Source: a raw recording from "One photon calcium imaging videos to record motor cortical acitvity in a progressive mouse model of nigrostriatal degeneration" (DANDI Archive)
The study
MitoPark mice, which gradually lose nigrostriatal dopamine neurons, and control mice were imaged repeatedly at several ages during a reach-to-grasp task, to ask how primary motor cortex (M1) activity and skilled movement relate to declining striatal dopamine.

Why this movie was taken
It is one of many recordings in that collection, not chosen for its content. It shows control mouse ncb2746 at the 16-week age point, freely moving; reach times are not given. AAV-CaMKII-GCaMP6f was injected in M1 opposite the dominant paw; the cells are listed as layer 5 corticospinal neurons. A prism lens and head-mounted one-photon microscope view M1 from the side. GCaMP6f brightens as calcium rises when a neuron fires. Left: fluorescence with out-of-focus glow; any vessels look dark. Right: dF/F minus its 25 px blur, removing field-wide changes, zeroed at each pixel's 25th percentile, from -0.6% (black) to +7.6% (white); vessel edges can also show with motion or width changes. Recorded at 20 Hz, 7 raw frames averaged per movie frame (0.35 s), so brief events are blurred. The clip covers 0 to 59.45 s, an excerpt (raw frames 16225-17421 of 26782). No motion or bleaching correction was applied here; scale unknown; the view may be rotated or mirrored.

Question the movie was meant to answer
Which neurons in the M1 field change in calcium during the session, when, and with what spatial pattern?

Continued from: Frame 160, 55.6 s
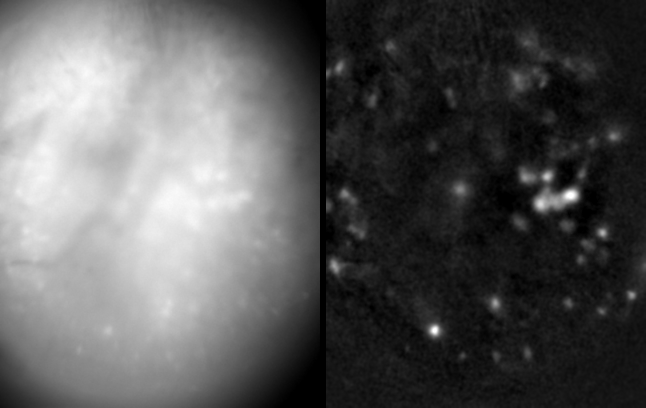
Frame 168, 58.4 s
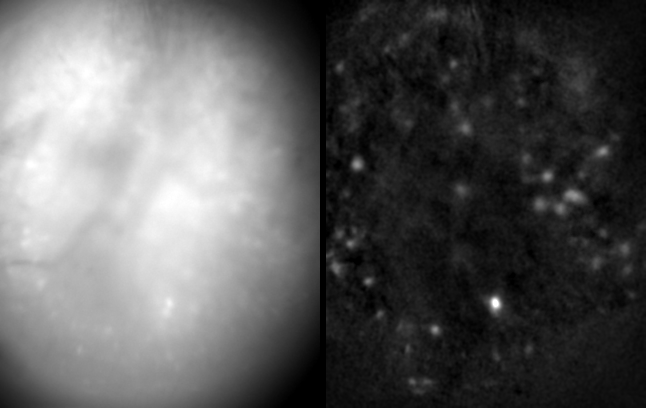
The ring's shared burst ends, and the strongest firing passes to a single distant neuron while a sparse set joins across the field. After 56.0–56.3 s the ring somata dim together with no strong second burst, so calcium clearance outpaces firing. One soma on the field-centre side looks slower because it peaks last, near 56.3 s, but it then halves in about two seconds like the rest. The thin process beside the ring fades too, compatible with a dendrite, but this does not settle which cell owns it.

The distant soma that had climbed for seconds declines from 56.0 s. The second distant soma, rising since about 54.6 s, pauses near 56.7 s, climbs again and is intense by 58.4 s, clear even in raw fluorescence. That two-step build-up over nearly four seconds suggests repeated spikes rather than one burst. The two cells rose together for about a second before parting, so their firing differs in duration, but some shared drive is not excluded.

Across the field, one soma appears at 57.4 s and peaks near 58.1 s as a cell elsewhere along that side, brightest at 57.4 s, fades. The hazy central patch weakens. By 58.4 s a soma beyond it and one at the ring's outer edge brighten. Raw fluorescence also rises by nearly 3% across the field, with faint streaks, so slight motion may contribute.

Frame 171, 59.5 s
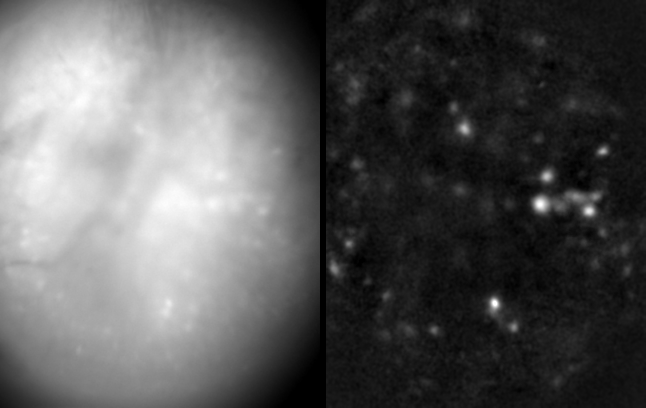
The ring fires again, led by the field-centre-side soma that also peaked at 54.9 s, so the lull after its last burst lasts only a few seconds. That soma jumps between 58.4 and 58.8 s, peaks at 59.1 s at about its earlier strength and is barely lower at 59.5 s, consistent with one strong burst. A soma across the ring appears at 59.1 s and strengthens, a dimmer site beside it emerges, and a third ring soma, last active near 56.3 s, dips and then rebrightens by 59.5 s. These staggered onsets again fit unequal shared input or local excitation.

Well away from the ring, two neighbouring somata beyond the central patch also brighten at 58.8 s; the smaller fades at once, the larger more slowly. Their rise alongside the ring leader hints at common drive, though coincidence is possible. The distant intense neuron begins to dim slightly as a cell beside it turns on, while the soma that peaked near 58.1 s clears its calcium. Glow across the whole field peaks near 58.8 s and then falls, so slight movement or neuropil activity may accompany this burst.

Across the minute, M1 activity recurs in overlapping local groups, with no demonstrated link to reaching.

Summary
Motor cortex pyramidal neurons, listed as layer 5 corticospinal cells, combine thalamic, cortical and local input and send motor commands to the spinal cord. Spike bursts let in calcium, which brightens GCaMP6f; the signal fades as calcium is cleared, here halving in about 1.8 s. Small, changing sets of neurons fired in turn over a mostly quiet background. At 0 s, activity was sparse. A loose cluster then produced repeated local bursts: four neighbours at 4.9 s, one dominant cell at 11.2 s, and a chain near 15.4 s, after which the field was almost quiet at 17.8 s. A larger burst began near 27 s, spread around a ring by 28.7 s, held in a few cells at 30.4 s and faded by about 35 s. Further local bursts followed near 37.8, 45.8, 53.5 and 59.1 s, separated by sparser periods such as 43–45 s. Distant neurons fired on their own schedules, some building up over several seconds. The changing membership probably reflects shared input reaching cells unequally, perhaps with local excitation.

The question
The movie answers this partly. It shows which sites changed and when: dozens of soma-like sites brightened, with the strongest and most repeated activity in the ring and chain. The 30.4 s frame shows this concentration best; 59.5 s shows the same region active with a different leader, while 0, 18.5 and 45.1 s show sparse or scattered activity. Within the ring, onsets cluster in time more than independent cells would. Across the rest of the field they do not, and ring and distant activity are not detectably related, so the pattern is local groups with overlapping membership plus largely independent distant cells, not one travelling wave. Blur subtraction hides whole-field changes: raw fluorescence rises 2–3% everywhere near 16, 37 and 59 s. This glow tracks slight sideways shifts of the image, so movement may contribute along with neuropil. Exact cell identities and counts remain uncertain because of overlap, out-of-focus light and motion. Without reach times, no event can be tied to movement, and one control excerpt says nothing about dopamine loss.

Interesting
First, the ring's leaders rotate, but the same sites return. One led at 11.5, 28.7 and 45.8 s; another burst near 19.6, 24.8, 27.3, 30.8 and 47.9 s. Two pairs recur: one at 4.9, 15 and 37.4 s, another near 27 and 45.8 s. This could be a local subnetwork whose members receive partly common input. I am fairly confident of the recurrence and unsure of the cause; better focus or stronger expression there could contribute, and a few repeats are thin evidence for a pair. Motion-corrected cell extraction, longer recordings and aligned reach video would test it.

Second, thin processes lit up with somata near 18.5, 28, 42 and 53.5 s, mostly pointing the same way. In the clearer cases they lost signal sooner than the cell bodies. They may be apical dendrites carrying back-propagating or dendritic spikes; in visual cortex, layer 5 dendrites also show faster calcium signals than somata (PMC6974354). My confidence is moderate, since vessel edges, motion or aligned cells could mimic them, and some beads had their own timing. Two-photon imaging of sparsely labelled neurons would distinguish these.

Third, some neurons built up slowly. One distant cell climbed for about seven seconds to 55.6 s, and another rose in two steps from 54.6 s to intense signal by 58.4 s. Such ramps suggest repeated firing, whereas a bright cell that only decays may simply be clearing calcium, and some cells clear it several times more slowly than others. Spike inference on longer recordings, checked by electrophysiology, would show whether these are different firing modes or different calcium handling.

